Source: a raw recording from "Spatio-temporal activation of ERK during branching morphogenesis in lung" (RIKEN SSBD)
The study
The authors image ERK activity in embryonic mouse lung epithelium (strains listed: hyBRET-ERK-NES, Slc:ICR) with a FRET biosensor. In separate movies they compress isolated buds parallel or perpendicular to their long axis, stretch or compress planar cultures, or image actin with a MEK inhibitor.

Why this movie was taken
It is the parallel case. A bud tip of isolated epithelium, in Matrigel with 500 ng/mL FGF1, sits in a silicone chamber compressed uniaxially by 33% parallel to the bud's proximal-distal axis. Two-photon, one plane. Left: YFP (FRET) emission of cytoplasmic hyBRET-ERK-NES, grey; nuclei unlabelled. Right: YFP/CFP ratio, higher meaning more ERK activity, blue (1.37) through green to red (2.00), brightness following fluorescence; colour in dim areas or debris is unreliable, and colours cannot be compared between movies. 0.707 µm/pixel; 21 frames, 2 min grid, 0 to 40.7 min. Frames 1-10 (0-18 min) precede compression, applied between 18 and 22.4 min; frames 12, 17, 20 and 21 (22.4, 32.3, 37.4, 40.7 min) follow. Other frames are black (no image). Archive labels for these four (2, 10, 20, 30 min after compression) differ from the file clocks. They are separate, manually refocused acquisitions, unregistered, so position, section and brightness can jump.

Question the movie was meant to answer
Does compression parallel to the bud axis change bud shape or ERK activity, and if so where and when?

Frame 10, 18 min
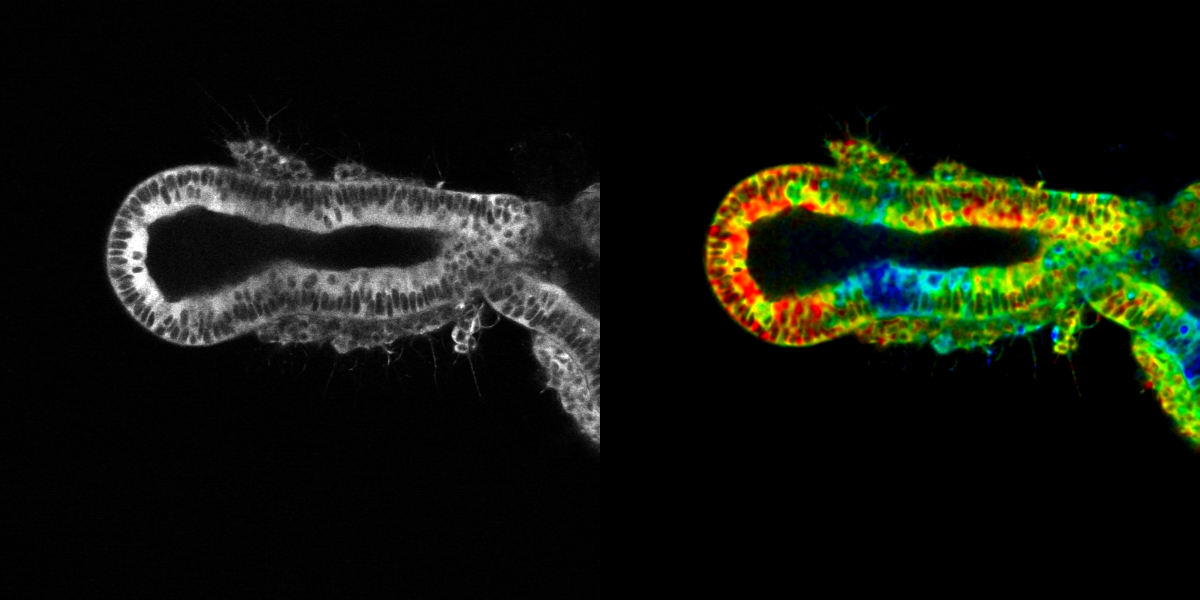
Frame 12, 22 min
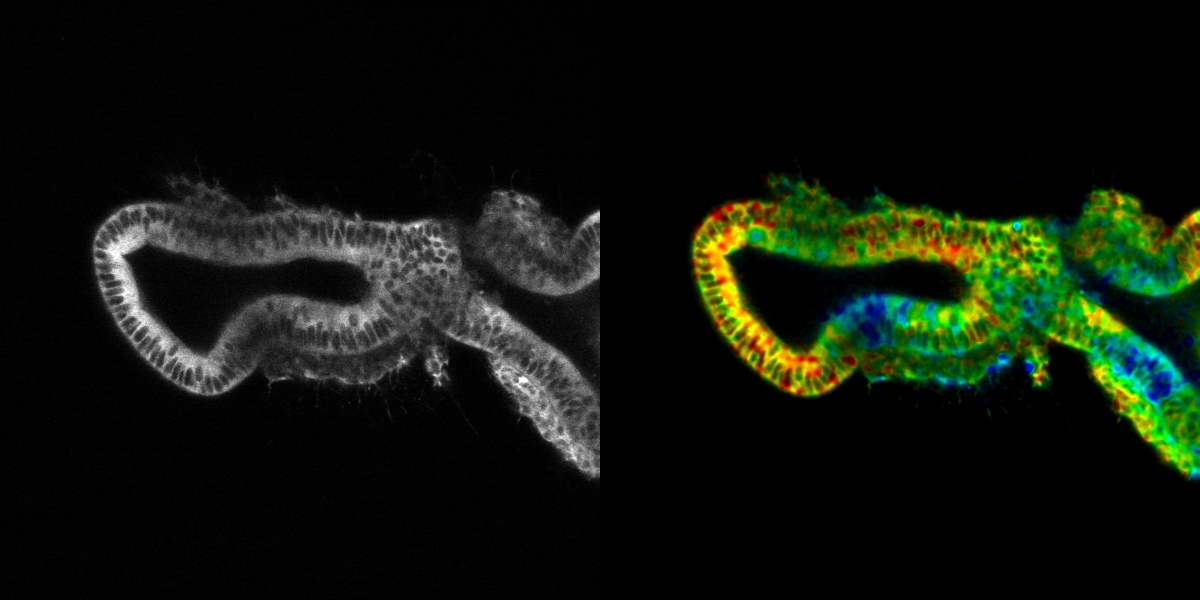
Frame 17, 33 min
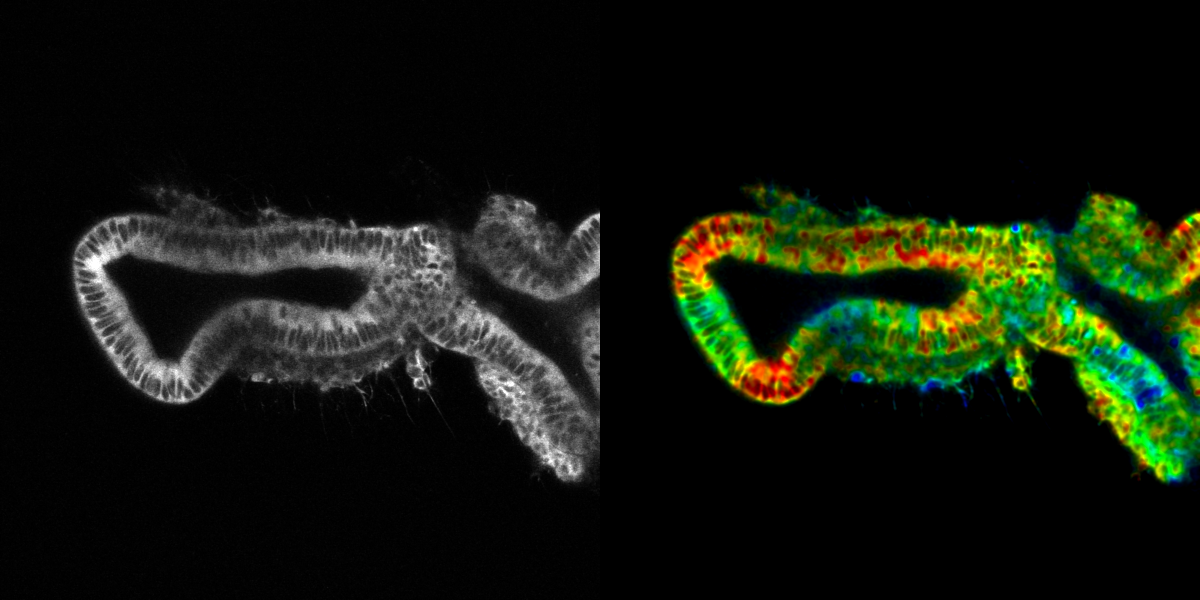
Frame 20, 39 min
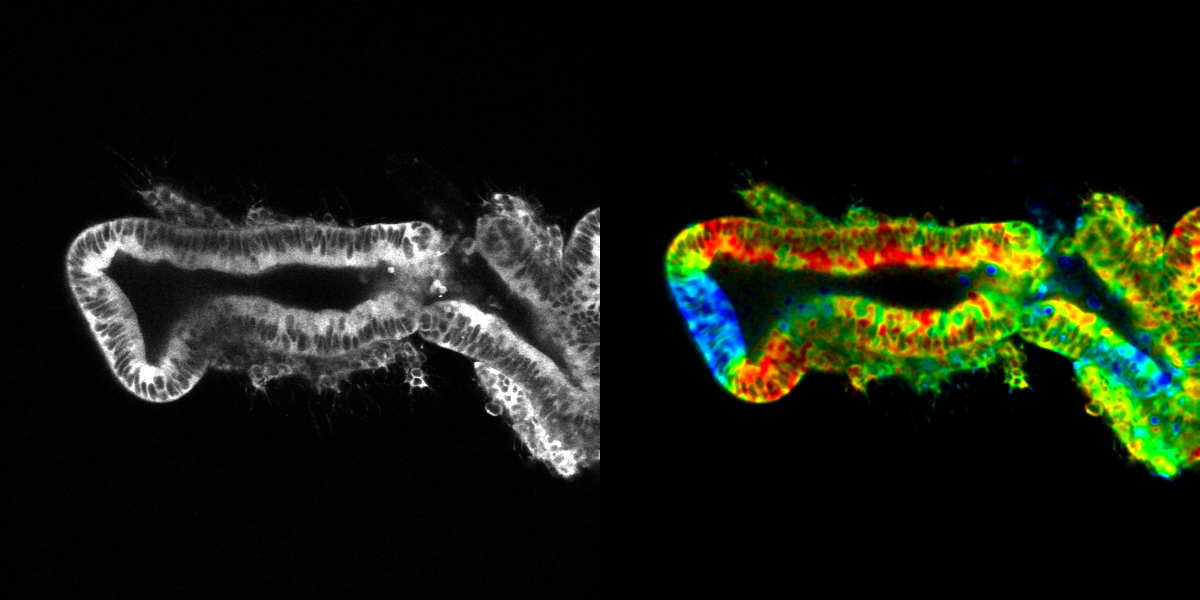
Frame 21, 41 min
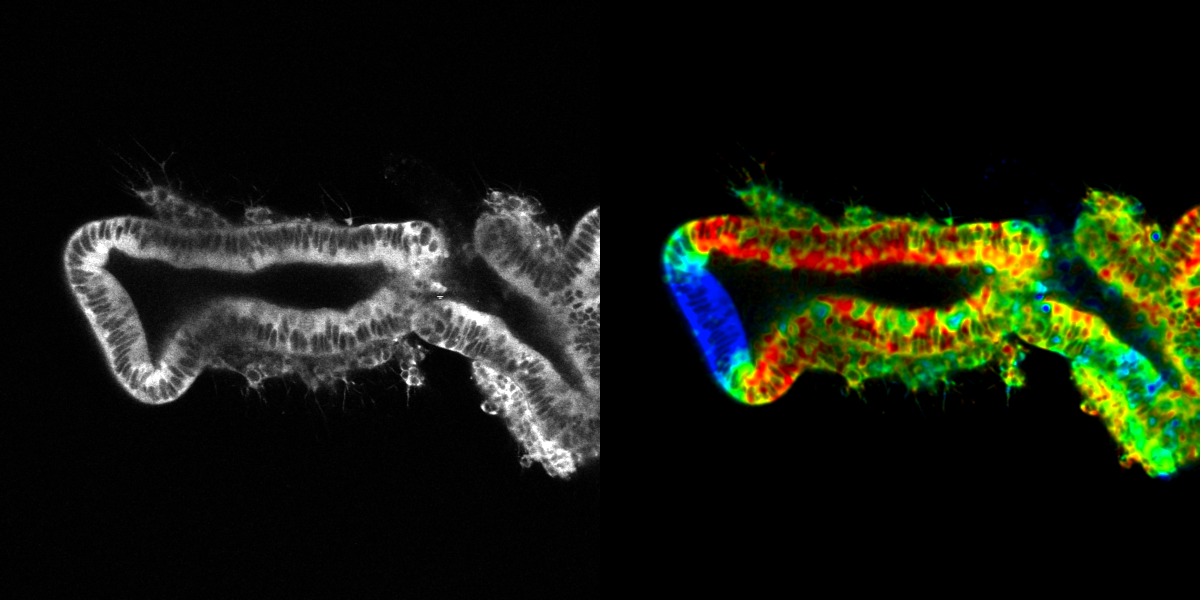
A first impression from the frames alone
ERK inactivation advances into still-curved shoulder cells. Seen: while the outline barely changes, the low domain lengthens from about 80 to 110 µm between the last two acquisitions. It takes in the outermost bend of one shoulder but only the near flank of the other. Inference: if the sections match, the low state moves beyond the flattened cells that may have triggered it, by roughly 5 µm/min per side on average. That would be a spreading switch-off rather than a direct readout of local curvature. Delayed independent responses, or a slightly different section, could look the same. The unequal advance at the two shoulders is itself unexplained.

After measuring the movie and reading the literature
Low-ERK zone widens differently at two bends
In one squeezed lung bud, the low-ERK zone on the flattened tip appears to grow into both bends, but at one bend cells that were already slightly low simply dropped further behind a fixed edge, and only at the other did the edge really step outward, by about one or two cell widths.

This rests on one bud, one pair of comparable images and two borders. The deciding tests, single-cell onset times and a block of cell-cell signalling, cannot be done with it. Mechanism is therefore untested.

When the bud is squeezed along its axis, its round tip becomes a flat face between two tight bends, and ERK activity falls on the face. The first reader saw the low zone lengthen between the last two images and suggested inactivation spreading into curved neighbours.

The lengthening is real: 76 to 114 µm at ratio below 1.60. The images show largely the same tissue, with wall patches matching at 0.84-0.93 after displacements up to 4.5 µm, and tissue beyond the zone is unchanged.

The two bends behave differently. At the upper bend a group of cells already stood slightly low (1.80) in frame 20 and fell to 1.58, while tissue beyond kept its high ratio. The outer edge moved only 1-6 µm at ratio 1.85-1.90, against 33-38 µm at 1.60-1.70. The same patch turns from yellow to cyan-green behind the same border. A model allowed to shift and deepen chooses no shift here. The large apparent advance is thus a threshold crossing a pre-existing shelf.

At the lower bend the edge did move, 7-11 µm at thresholds from 1.50 to 1.90, roughly one or two cell widths (width inferred). Cells still high in frame 20 fell by 0.13; none of 150 overlapping control windows changed by more than 0.071. Here an 8 µm shift fits better than in-place decline (0.027 against 0.046). This speaks against a purely in-place account. Short-range spreading and graded delay both predict it, and 3-6 µm of misregistration would remove a third to over half of it.

One part of the reader's reasoning holds: the bends have similar curvature (0.030 and 0.028 per µm) but ratios of 1.59 and 1.91, so present basal curvature in this plane does not alone set ERK. Apical or out-of-plane shape and strain history remain possible.

Processing could contribute. The ratio is smoothed, the display clips the core, the plane was refocused by hand, and most upper recruitment fell between frames 17 and 20, which cannot be matched. The quoted speed is unsafe, since the interval is 3.3 or 10 min.

The perpendicular movie shows no such zone, but is no replicate. Curvature-linked ERK in this tissue is published (PMC11364422); the source paper could not be read. What may be new is the unequal behaviour of two similar bends, in one bud.

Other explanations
1. Cell-to-cell spreading switch-off, about 25%. For: the parallel 7-11 µm step at 1 of 2 borders, preferred over in-place decline (0.027 vs 0.046); low state in still-curved cells; growth between frames 17 and 20. Against: the other border's outer edge is stalled (1.4-6.4 µm); two frames give no onset order. A graded delay predicts the same shift.
2. Instantaneous in-plane basal curvature alone, about 5%. Against: shoulders of 0.030 and 0.028 per µm have ratios 1.59 and 1.91 in frame 21; near-flat stretches in the perpendicular movie are not low. Delayed, apical, 3D curvature or strain readouts are not excluded.
3. Different section of a fixed low cap, under 10% overall. Against: texture match. Lower NCC than consecutive frames means a micrometre-scale refocus could contribute to the lower step.
4. Registration error: moving the match 3 µm cuts the lower drop (100-115 µm) from 0.12 to 0.08, 6 µm to 0.05; the upper drop stays 0.18-0.24.
5. Display or global ratio artefact: threshold choice sets the apparent speed and clipping hides the core; unchanged ratio beyond the shelf (1.94 to 1.96) excludes a global shift.
6. Cells sliding round the bend: displacements of at most 4.5 µm cannot give 33-38 µm.

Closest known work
Nearest opened: PMC11364422 (passages read): ERK FRET activity correlates with cross-sectional curvature in embryonic mouse lung epithelium. Same: tissue, type of sensor, curvature/ERK relation. Differs: static measurement with FGF10; no compression or border movement in the passages read. Left as new, if the source paper lacks it: two bends of equal in-plane curvature with different ERK and different border behaviour, in one bud.
Abstracts only, not opened: PMC4337632 (radial spread of ERK activation in mouse skin), PMC7935486 (ERK activation waves in cochlear duct), PMC8548211 (EGFR ligands in ERK activation waves). All concern activation, not inactivation. These searches gave no spreading ERK inactivation after flattening.

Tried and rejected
- Following cells from frame 12 to 17 to 20: inconsistent matches, not used.
- In-place decline as one law for both borders: fails at the lower edge (residual -0.09 to -0.10; 0.046 vs 0.027).
- A front at the upper border: best shift 0 µm in a check. The pure-shift fit of a check (0.091) had only a fixed deepening and was an unfair rival; a check replaces it.
- A front speed: advance depends on threshold above, and the interval is disputed (3.3 or 10 min).
- Refocus size could not be measured from one plane.

